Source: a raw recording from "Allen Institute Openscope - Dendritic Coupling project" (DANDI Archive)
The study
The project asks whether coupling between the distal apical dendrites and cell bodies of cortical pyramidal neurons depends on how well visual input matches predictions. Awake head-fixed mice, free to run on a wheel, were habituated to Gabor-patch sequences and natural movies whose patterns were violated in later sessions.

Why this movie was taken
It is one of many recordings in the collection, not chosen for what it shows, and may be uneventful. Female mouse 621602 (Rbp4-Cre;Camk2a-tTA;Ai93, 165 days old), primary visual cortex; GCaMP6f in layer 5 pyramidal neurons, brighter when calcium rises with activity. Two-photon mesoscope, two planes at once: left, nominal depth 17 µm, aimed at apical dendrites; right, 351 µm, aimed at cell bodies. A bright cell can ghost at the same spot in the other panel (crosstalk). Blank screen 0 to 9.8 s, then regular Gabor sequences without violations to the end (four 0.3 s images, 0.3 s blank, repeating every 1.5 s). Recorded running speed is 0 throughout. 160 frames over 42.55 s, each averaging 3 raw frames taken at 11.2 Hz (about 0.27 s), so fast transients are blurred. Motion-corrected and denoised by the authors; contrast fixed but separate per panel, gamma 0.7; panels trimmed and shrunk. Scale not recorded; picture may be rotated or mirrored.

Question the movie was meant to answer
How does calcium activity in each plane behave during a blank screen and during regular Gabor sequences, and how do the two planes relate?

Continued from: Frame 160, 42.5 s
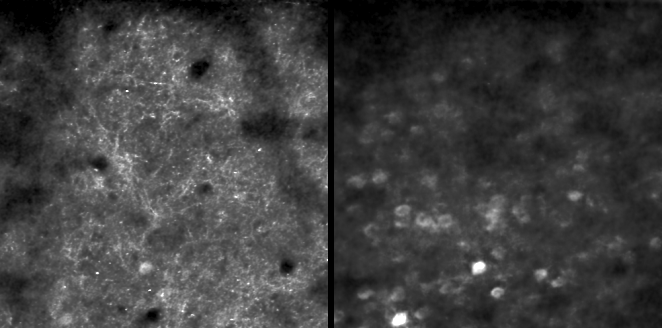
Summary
Layer 5 pyramidal neurons spike at deep cell bodies, and their apical dendrites branch into tufts near the surface. GCaMP6f reports calcium entering either compartment, and back-propagating spikes or dendritic calcium spikes can link the two. Both compartments were already active on the blank screen: short tuft segments flashed at 1.6 s, a forked branch at 6.4 s, and single somata at 1.9 s and around 9.4 s.

During the Gabors, somata fired sparsely and at staggered times. An edge soma burst at 16.3 and 18.2 s, and at least four somata rose almost together by 19.0 s. The steadily bright neuron fired its longest burst from about 35.9 s, staying strongly lit through 38.8 s and filling its proximal dendrites in two waves. Tuft events usually lasted under a second and often involved several branches at once. At 28.1 to 29.4 s three groups of tuft branches fired in succession while many somata rose modestly. Some tuft groups recurred, one at 17.4 and 20.1 s and a hooked group at 28.4, 35.1 and 38.0 s. Faint plateaus lasting two to three seconds either side of strong events probably come from the denoising, and other gradual changes from slight focal drift.

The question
The movie answers partly. Both planes show sparse, brief, local events on the blank screen and during Gabors, with no abrupt rise at 9.8 s; a spontaneous swell peaking at 9.4 s was already falling then. Events became denser after about 25 s, long after the Gabors began. No single cell followed the sequences reliably. The diffuse background of both planes did carry a weak 1.5 s rhythm after about 26 s, highest about 0.7 s into each sequence and roughly a third the size of the spontaneous swells. It was absent in the earlier sequences, so visual drive is possible but not secure.

The planes are related at the level of the whole field: their diffuse signals rise and fall together, including on the blank screen. Shared network activity would explain this, although crosstalk may contribute. Single soma-tuft coincidences (26.0 and 34.0 s) involved different cells and different branches, and one set of tuft processes was active both with a soma (24.9 s) and without it (13 s). The strongest candidate link is a dim deep soma that rose with the hooked tuft group all three times. In other work, nearly all layer 5 tuft events have a somatic partner, while about 40% of somatic events fail to reach the distal tuft (PMC6974354), so somatic bursts without tuft signal, as at 19.0 s, do not argue against coupling. Superficial patches directly opposite bright somata are probably crosstalk. Without traced dendrites, neither coupling nor its absence is shown.

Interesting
1. One soma was bright throughout and stayed strongly active for about three seconds from 35.9 s. It may express much GCaMP, fire unusually long bursts, or be unhealthy. The sustained burst is fairly secure; its cause is not. Targeted electrical recording and repeated imaging of baseline and nuclear filling would separate these.

2. A hooked tuft branch and its companion spots fired together at 28.4, 35.1 and 38.0 s, and each time the same dim soma, about a quarter of the field away, rose with them. They may be two ends of one neuron, or two cells sharing input during busy moments. I am fairly confident of the repeated timing, less so of the link. Tracing the apical dendrite through a depth stack, and a longer recording, would decide.

3. Both planes swell together for about a second at a time, sometimes with several somata bursting, as at 9.4 and 19.0 s, without a fixed place in the stimulus. These may be brief rises in cortical state, or partly light shared between planes. Confidence in the joint swells is high, in their cause low. Recording pupil size and local field potential, and measuring crosstalk, would test it.

